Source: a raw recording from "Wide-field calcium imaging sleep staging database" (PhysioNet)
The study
A collection of GCaMP recordings of 12 mice, taken at 16.81 Hz and scored by the authors in 10 s epochs as wake, NREM sleep, REM sleep or artefact. This movie is one minute from mouse Ms6.

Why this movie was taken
It is one of many recordings made for a sleep-staging database, not to show a particular event. The minute was chosen to hold a change of state if there was one; it may be uneventful. Authors' scores: REM sleep for 0-30 s, awake for 30-60 s. No stimulus is mentioned. The view is live widefield GCaMP imaging of the whole dorsal cortex, front apparently up; single cells are not resolved. Grey level shows signal change: mid-grey is baseline, white +2.6%, black -2.6%; outside the brain is black. The whole-brain mean appears to have been removed, so shared slow waves are hidden and regions can look opposed. There are 504 frames over 60 s (about 0.12 s each), each the mean of 2, enlarged 4-fold, with one contrast throughout; a file check suggests only about 252 are distinct. Scale is not recorded.
Question the movie can be used to ask: does the pattern of cortical calcium signal differ between the epochs scored REM sleep and awake, and if so where and when?

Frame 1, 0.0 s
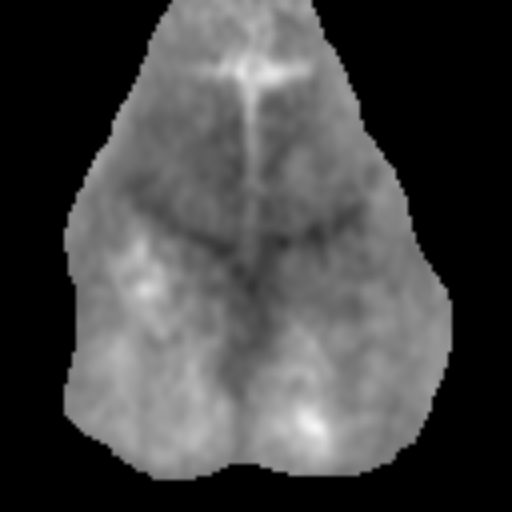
The dorsal cortex of a live mouse is seen from above: probably the olfactory bulbs at the front tip, then frontal and motor areas, somatosensory cortex at the sides, visual areas at the back and retrosplenial cortex along the posterior midline. Neurons here fire under thalamic drive, connections between areas and across the callosum, and neuromodulators that change with sleep state. Spiking lets calcium in, and GCaMP fluoresces more; each patch pools many cells and their processes. In REM sleep, acetylcholine is generally high and noradrenaline nearly silent; waking restores noradrenaline and sensorimotor engagement. The recording can test whether that switch redistributes cortical activity.

The authors score this moment as REM, which one frame cannot confirm. Posterior cortex stands above the brain-wide mean, with a strong caudal focus in one hemisphere and another in the probable somatosensory cortex of the other, so activity is patchy and not mirrored. The caudal focus lies only about a third of the way from midline to cortical edge, so what I call the caudal visual focus is probably medial visual or neighbouring retrosplenial cortex rather than the centre of primary visual cortex. Frontal-motor cortex and the posterior midline, probably retrosplenial, sit lower; with the mean removed, this is relative and need not mean silence. The bright midline stripe and frontal crossbar follow the sagittal sinus and the rostral rhinal veins that join it behind the olfactory bulbs [PMC4466257], so they probably report blood or residual optical signal; the dark arcs may likewise be vessels or skull sutures.

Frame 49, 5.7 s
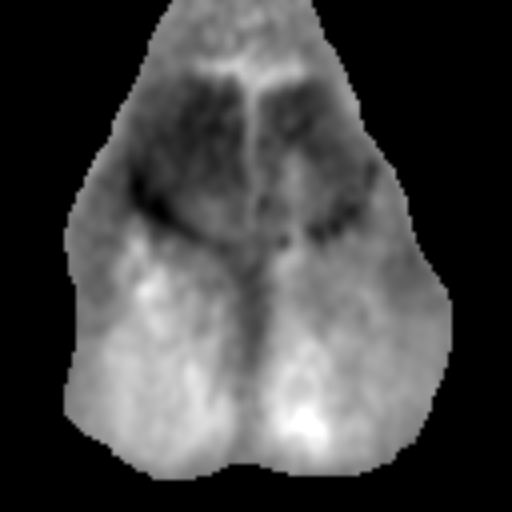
Cortical activity abruptly splits along the front-back axis late in this interval, still within the epoch scored REM. For about 5 s the balance only wavers: motor patches on both sides of the midline rise modestly around 1-3 s, then frontal cortex dips and partly recovers. Between 4.8 and 5.7 s, visual and neighbouring posterior cortex brightens in both hemispheres while frontal-motor cortex falls well below the mean, more deeply in one hemisphere.

The near-simultaneous bilateral rise probably reflects shared thalamic or neuromodulatory drive plus callosal coupling. In other mouse imaging, REM favours occipital over motor cortex, which fits, but mean removal could make a posterior surge alone darken the front. The arc also deepens on one side, so a blood-volume contribution is possible.

The somatosensory and visual foci I read as patchy activity stay in place throughout, so they may partly be fixed baseline offsets.

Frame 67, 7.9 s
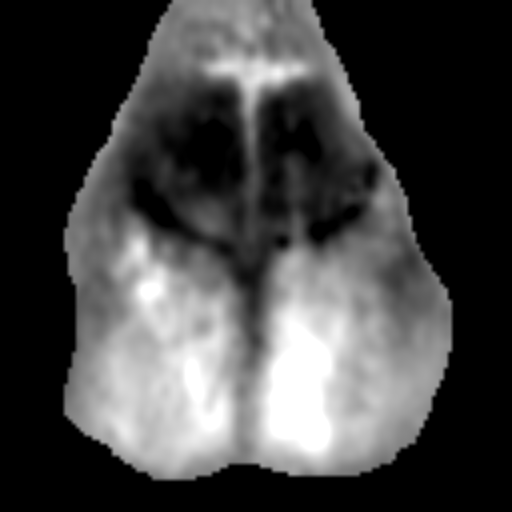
The posterior-over-frontal split returns as a second, stronger surge, so posterior cortex is probably being driven in bouts during this REM-scored epoch. The first contrast eases slightly by about 6.8 s, as frontal-motor cortex partly recovers, then rebuilds and jumps between 7.5 and 7.9 s. The increase is strongest in paramedian bands of both hemispheres, larger in the hemisphere with the stronger visual focus, where activity extends forward from that caudal focus.

These bands probably include medial visual and retrosplenial cortex. I earlier called the dark midline retrosplenial, but its narrow core is more likely the sinus. Other mouse imaging finds retrosplenial cortex the most active dorsal area in REM and motor cortex suppressed [PMC9653484], which fits; the drive is probably thalamic and cholinergic in part.

Frontal-motor cortex drops on both sides while the lateral margins and the front pole, probably olfactory bulb, stay near baseline, so simple uniform mean subtraction is a less complete explanation. The subsecond jump suits neuronal calcium. However, nearly the same map, arcs included, also flickers weakly from frame to frame, which is fast for GCaMP to switch off, so pulsation, motion or another shared optical signal probably adds to it.

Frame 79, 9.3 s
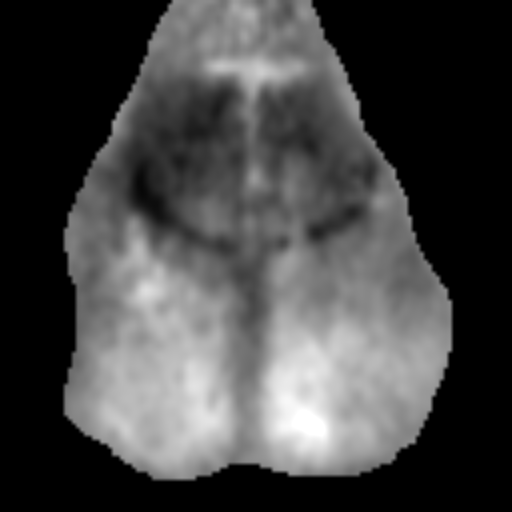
The second posterior surge subsides over about 1.4 s, so this looks like the falling phase of a bout within the REM-scored epoch rather than a change of state. In the less active hemisphere, where the signal stays within range, the forward part of the paramedian band, probably retrosplenial and medial visual cortex, peaks about 0.3 s before the caudal part, and the two then lose a similar amount. In the more active hemisphere the forward part fades visibly while the caudal visual focus remains the last strong patch, but that focus sits at the ceiling of the display, so its own decline is partly hidden. Frontal-motor cortex climbs back toward the mean in both hemispheres but stays below it, so the front-back bias weakens without reversing.

The decay is slower than the abrupt rise, as expected if firing drops while calcium is cleared and GCaMP releases it, though drive may simply wane gradually. The slight forward lead suggests that drive is withdrawn unevenly, but only weakly.

The vessel-like arcs, and the crossbar's contrast with the cortex behind it, fade on the same schedule, keeping a blood or motion contribution possible. The somatosensory focus dips too, so it is not purely a fixed offset, as I had suggested.

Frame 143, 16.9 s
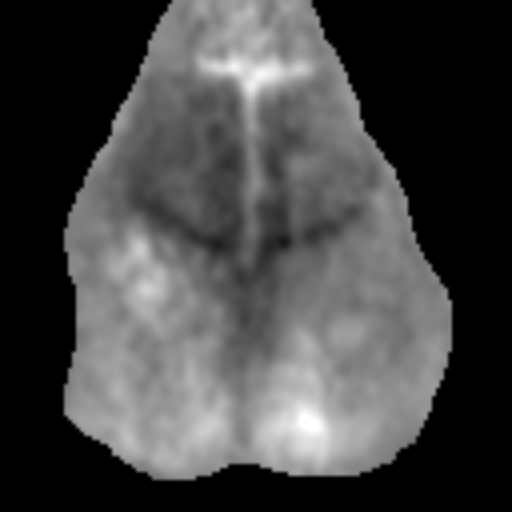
The posterior cortex surges a third time within the REM-scored epoch and then loses its lead in steps, so the fall I described at 9.3 s was only a lull. By 10.6 s the paramedian bands, probably retrosplenial and medial visual cortex, are strong again in both hemispheres, and frontal-motor cortex is deeply below the mean. The contrast holds for about 2 s, falls by nearly half between 12.9 and 15.2 s, and then eases slowly to 16.9 s. The whole decline lasts much longer than GCaMP decay alone would need, so the underlying drive probably wanes in steps.

The retreat is uneven. Lateral motor cortex recovers most, while strips beside the frontal midline, probably medial motor and cingulate cortex, stay low. Anterior retrosplenial cortex goes from near or slightly above the mean to below it, widening the dark midline zone from about 14.4 s. Reduced retrosplenial firing could explain this, as could a delayed rise in blood volume absorbing light.

The caudal visual and somatosensory foci outlast the surge, again suggesting a partly fixed offset beneath their fluctuations. Such variation within REM means one frame cannot identify the state.

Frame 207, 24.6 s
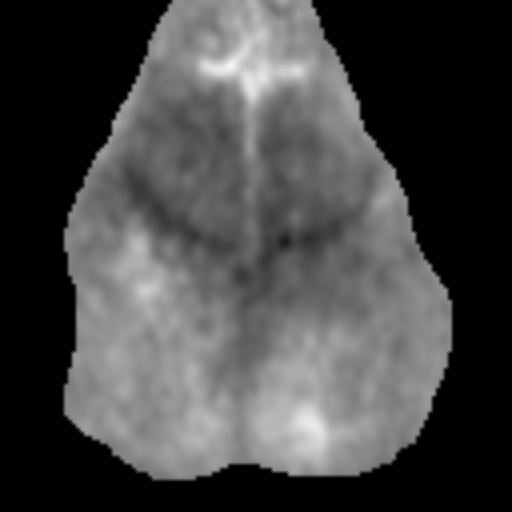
The posterior cortex shows a fourth, much smaller surge near 18.3 s, still in the REM-scored epoch, then its lead over frontal cortex falls to about half over the next 5 s. Caudal visual cortex rises by only about 0.2% in both hemispheres, for about a second, as medial motor cortex dips. This time anterior retrosplenial cortex stays below the mean, so the surge is more confined to caudal areas than the third one was. The bouts therefore probably recruit different mixtures of posterior areas.

At 23.3 s the front-back contrast is the weakest of this interval, and lateral motor cortex near the stronger visual focus is close to the mean. The contrast then barely changes to 24.6 s, with the posterior lead still present, so the REM-scored pattern weakens without reversing. The low zone behind the dark arc in that hemisphere, in probable medial somatosensory-parietal cortex, deepens around 18 s and then partly recovers after 22 s. Local firing may have fallen, or blood volume risen.

The arc still weakens as the split weakens, so a vascular or motion share remains likely. The frontal crossbar does not follow it: it stays bright to about 22 s while the split is already waning, so the veins carry a signal of their own.

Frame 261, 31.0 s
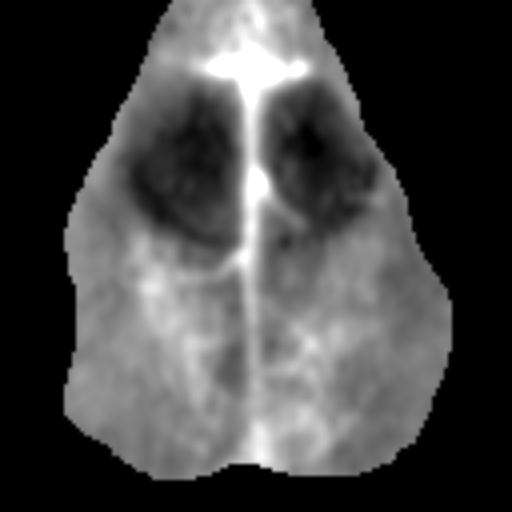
The cortex leaves its REM-scored pattern and enters a different one just before the scored awakening at 30 s, a boundary set only by the 10 s scoring grid. The posterior lead persists to 26.7 s, then fades until, at about 28.6 s, the front-back difference is small. The dark midline zone dissolves over 27.5-29 s as anterior retrosplenial cortex climbs to the mean. From 29.0 s frontal-motor cortex falls in both hemispheres and parietal and medial visual bands rise. By 29.6 s this split is established, and it is more symmetrical than the earlier ones though shallower than at 7.9 s; the sharper frame at 31.0 s is a brief excursion on top of it. The caudal visual focus drops to about a third of its earlier strength by 28.6 s and only partly recovers, which weakens my fixed-offset explanation.

The sinus and its branching veins brighten sharply from about 29.4 s. Awakening probably restores noradrenaline; other mouse work finds that the large REM rise in blood volume reverses within seconds on waking [PMC7758068], which would reduce absorption in veins. A vein carrying little GCaMP would also brighten if the removed brain-wide mean fell, and movement or imperfect haemoglobin correction could add to this. The frontal drop therefore need not mean silent motor neurons: it may be local hyperaemia, or less gain than elsewhere once the mean is removed.

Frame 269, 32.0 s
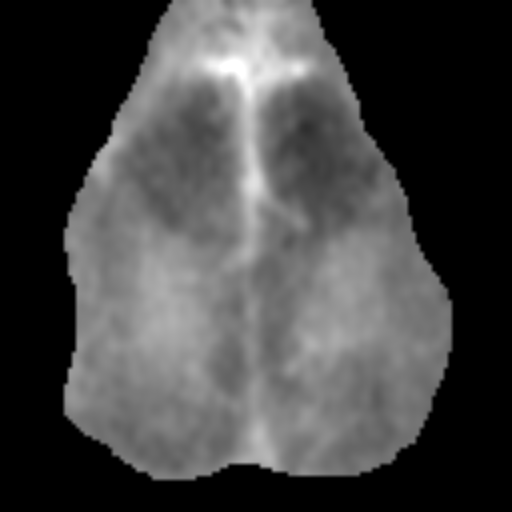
Early scored waking keeps the frontal-posterior split but lets it ease: averaged over several frames, its depth falls by only about a quarter between 31.0 and 31.9 s. The extreme at 31.0 s lasted a single frame on a split already present since about 29.6 s, so it was a flicker rather than a separate cortical event. Frontal-motor cortex climbs toward the mean in one hemisphere and much less in the other, and stays below it in both. Parietal and probable medial somatosensory cortex keeps a weaker, roughly mirrored lead, while the caudal visual patches nearly merge with the mean.

The recovery is jerky: contrast drops between 31.0 and 31.1 s, partly returns by 31.5 s, dips at 31.6 s, rebounds at 31.8 s and falls again. These steps are too fast for blood volume, and probably for GCaMP decay too. Frontal flicker of similar size was already present in the REM-scored half, so the jerks are not evidence of movement at arousal; pulsation, motion or a shared optical fluctuation are all possible. The sinus flickers too but remains bright, so whatever lit the veins has not yet passed. The broad parietal lead, smoother and less vessel-shaped, is the likelier neuronal part, perhaps sensory or postural activity on waking.

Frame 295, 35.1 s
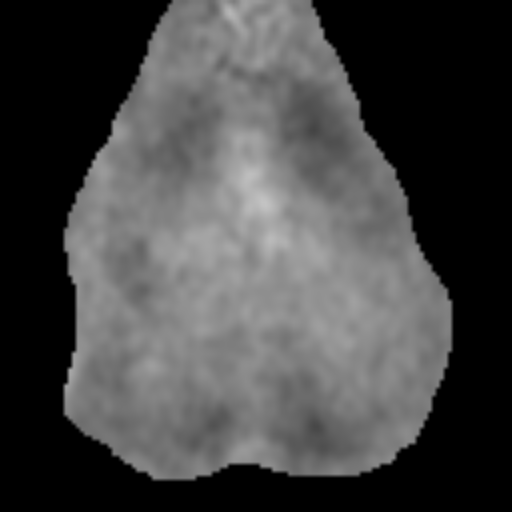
The awake cortex moves into a pattern unlike either REM or the first seconds of waking: medial cortex leads while both ends lag. At 32.4 s the frontal-parietal split is about half as deep as at 31.0 s, and it drains away over the next 1-2 s. The rear part of motor cortex and the retrosplenial strips climb to the mean, leaving anterolateral frontal cortex low in both hemispheres. Caudal visual cortex sinks below the mean in both hemispheres by about 33 s, reversing its REM lead and arguing further against a fixed offset there.

The sinus and frontal crossbar fade over the same period, and the crossbar briefly turns darker than its surroundings. Arterioles constrict within a few seconds of waking from REM in other mice [PMC7758068], so blood volume resettling may contribute, but the crossbar loses most of its brightness within about 0.5 s near 33.5 s, which suggests motion or a change in the removed mean as well. By 35.1 s a diffuse rise straddles the midline in medial motor, probably hindlimb-trunk, cortex. It is broader than the sinus and grows as the vein fades, so neuronal activity is plausible, perhaps postural or limb movement, but no behaviour is shown.

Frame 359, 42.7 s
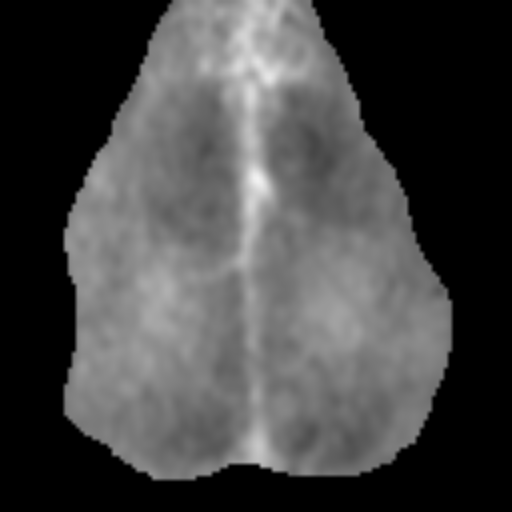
The awake cortex does not settle: medial and parietal areas rise in turn while caudal visual cortex stays below the mean, deepest around 39-41 s, opposite to its REM lead. Parietal cortex first rises clearly in one hemisphere only, near 35.7 s, for about a second. By 40.2 s a patch straddling the midline in probable hindlimb-trunk motor cortex has strengthened on both sides. By 41.4 s parietal and probable somatosensory cortex leads again, as a broad band in that same hemisphere and a smaller patch in the other. The repeated bias to one side suits lateralised limb or whisker input, though no behaviour is shown.

By 42.7 s frontal-motor cortex is low in both hemispheres and parietal patches are roughly mirrored, partly recreating the pattern at 31.0 s, so that pattern is not unique to awakening.

The sinus and crossbar brighten briefly near 37.1 s, darken by 41.4 s, then turn bright again, most of that last change coming in a single 0.12 s step at 42.0 s. Blood volume cannot change that fast, and GCaMP would be slow to shut off, so movement or another optical jump probably contributes. Over slower changes, a vein carrying little GCaMP would also brighten whenever cortex-wide activity, and so the removed mean, falls.

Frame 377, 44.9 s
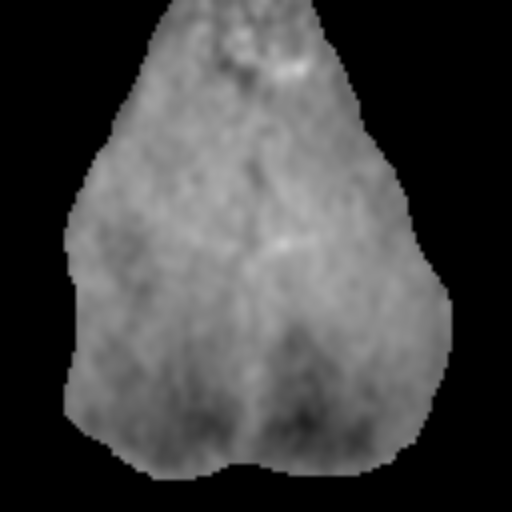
The awake cortex swings to nearly the reverse of its REM-scored pattern: frontal-motor cortex rises to slightly above the mean while caudal visual cortex falls well below it in both hemispheres. The switch builds from about 43 s. Frontal-motor cortex reaches the mean by about 43.6 s in one hemisphere and 44.4 s in the other, and visual cortex has made about half its descent by 43.8 s before dropping again between 44.1 and 44.5 s. Meanwhile mirrored parietal, probably somatosensory, patches lead, dipping and recovering together, until they fade by 44.1 s, one outlasting the other.

The sinus behind the frontal pole loses most of its brightness by 43.1 s, while the parietal patches still stand out, so they do not depend on the sinus signal; the crossbar, however, stays bright until about 44.3 s. That favours neuronal activity in the patches, perhaps bilateral sensory input followed by motor engagement, though no behaviour is shown.

The visual drop is deeper and more local than the broad frontal rise, so mean removal alone is a poor explanation; reduced visual drive or locally increased blood absorption could contribute. A vessel-like streak, probably part of the earlier dark arc, is now bright, so vascular or motion signal remains.

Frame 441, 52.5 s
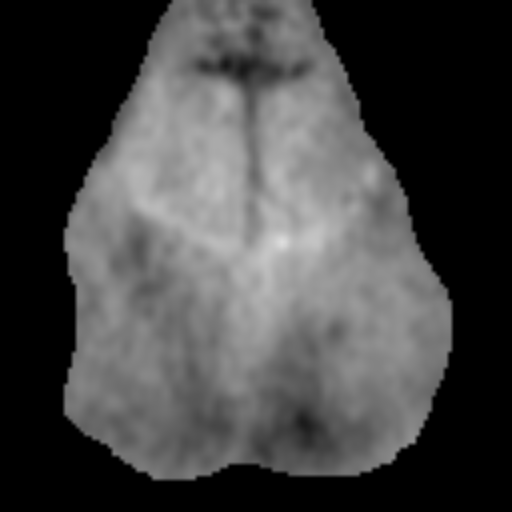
The awake cortex holds the frontal-over-visual balance that appeared at 44.9 s for nearly 8 s, so it is a sustained waking pattern rather than a brief swing, and motor activity comes in at least two bouts within it. By 46.2-47.4 s motor cortex rises mainly in the hemisphere with the deeper visual trough, along with somatosensory patches behind it. The rise fades by 48.7 s. By 50.0-51.2 s caudal motor cortex, probably hindlimb-trunk, rises strongly on both sides of the midline while patches lateral to it dip, then weakens by 52.5 s. One-sided and then bilateral movement could produce this, but no behaviour is shown.

The anterior sinus, its tributaries and the frontal crossbar darken by 46.2 s and stay dark even when the motor patches fade. GCaMP-poor veins would darken this way if mean cortical activity rose, though more blood could do the same. The sinus lies between the motor patches, which therefore are not venous signal. Visual cortex stays low, partly recovering on the shallower side; withdrawn REM drive remains plausible.

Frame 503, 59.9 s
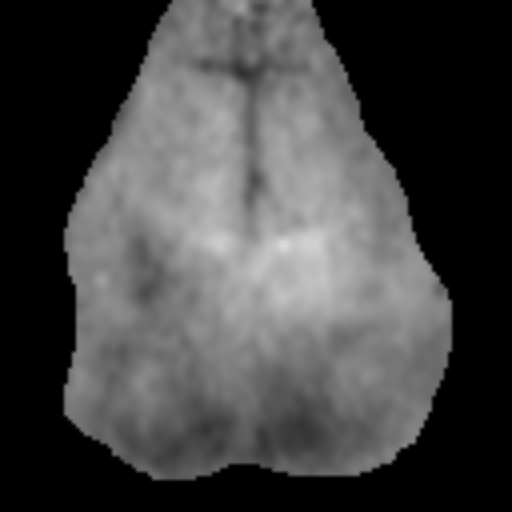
The awake cortex runs one more sensorimotor bout and ends the minute with visual cortex still below the mean. By 55.0 s caudal motor cortex, probably hindlimb-trunk, rises on both sides of the midline, with medial parietal cortex stronger in one hemisphere and mirrored caudolateral patches. By 56.2 s activity lies further forward in motor cortex and the caudolateral patches have faded. At 58.7 s probable somatosensory-parietal cortex dips in both hemispheres, then by 59.9 s medial parietal cortex rebounds mainly on one side. Movement and its sensory feedback could drive this; the dip could be delayed hyperaemia, though its reversal within 1.2 s favours neurons.

The sinus and a side vein are darkest during the bout and nearly vanish at the dip, as expected if GCaMP-poor veins track the removed mean, though blood or motion remains possible.

Across this minute, REM-scored cortex favours posterior areas in bouts, whereas later waking favours sensorimotor over visual cortex. The reversal settles about 15 s after the scored awakening, and it is a single transition.

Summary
Cortical neurons fire under thalamic, intracortical and neuromodulatory drive; GCaMP reports the resulting calcium, here relative to the brain-wide mean. During the REM-scored half, medial visual and probably retrosplenial cortex rose over frontal-motor cortex in repeated bouts (strong at about 5.7, 7.9 and 10.6 s, small at 18.3 s) separated by lulls. Bouts differed in extent: anterior retrosplenial cortex joined the third but not the fourth. The posterior lead faded by about 28.6 s. From 29.0 s, just before the scored awakening, frontal-motor cortex fell symmetrically, parietal bands rose and the veins brightened. This split, shallower than the REM one, peaked for one frame at 31.0 s and drained by about 34 s. Caudal visual cortex was below the mean from about 33 s, while medial motor and parietal areas rose in turn. A milder frontal-low pattern returned at 42.7 s. From 44.9 s sensorimotor cortex generally led visual cortex, with one-sided and bilateral motor bouts, until the end. Restored noradrenaline and movement probably contributed, but neither was measured.

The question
Yes for this mouse, but the cause is only partly neuronal at best. REM-scored cortex favours posterior areas, strongly at 9.3 s but weakly at 0.0 s, as other mouse imaging finds for retrosplenial and visual over motor cortex [PMC9653484]. Late waking shows nearly the reverse (44.9-59.9 s). The change is staged: 31.0 s keeps a frontal low after the scored awakening, and 42.7 s shows a milder version with visual cortex already low. A second REM-to-waking minute from this mouse gives almost the same REM map (spatial correlation 0.99) and also reverses late, whereas an NREM minute from it has no such map (spatial spread 0.2% against 0.8%). A REM-to-waking minute from mouse Ms7 does not show the split, so it may not generalise. The baseline is not this minute's own average, since posterior cortex stays positive overall, so the opposite signs are not built in that way. Mean removal still makes every rise relative, and state cannot be separated from movement or blood volume.

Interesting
1. The waking pattern settles about 15 s after the scored awakening, visual cortex changing before frontal cortex; the second REM-to-waking minute of this mouse shows the same order and a similar delay. Cortical areas may leave REM at different times, or movement may begin late. Timing is clear to within the 10 s scoring, cause uncertain. Align many awakenings to EEG, EMG and video.

2. The sinus and its tributaries switch from very bright at 31.0 s to dark at 52.5 s, and at 42.0 s they jump by over 1% in a single 0.12 s frame. GCaMP-poor veins may report the removed mean in reverse, but such a jump is too fast for blood volume, so motion or another optical change must join in. Confidence is moderate. Compare the unsubtracted signal, haemoglobin reflectance and GFP-control mice; GFP alone gives activity-sized, regionally uneven signals [PMC12119086].

3. The REM map, with its lateral somatosensory focus, caudal visual focus and dark arcs, also appears as the main frame-to-frame flicker (above 2 Hz, spatial correlation about 0.9), and it does so in waking as well as REM. The foci are bright in REM (0.0, 9.3 s) and dark at 59.9 s. They could be local circuits strongly modulated by state, or a fixed optical map scaled up and down by a shared signal. Confidence in the recurrence is high, in its cause low. Map sensory areas, record spikes at the foci, and repeat in GFP mice.

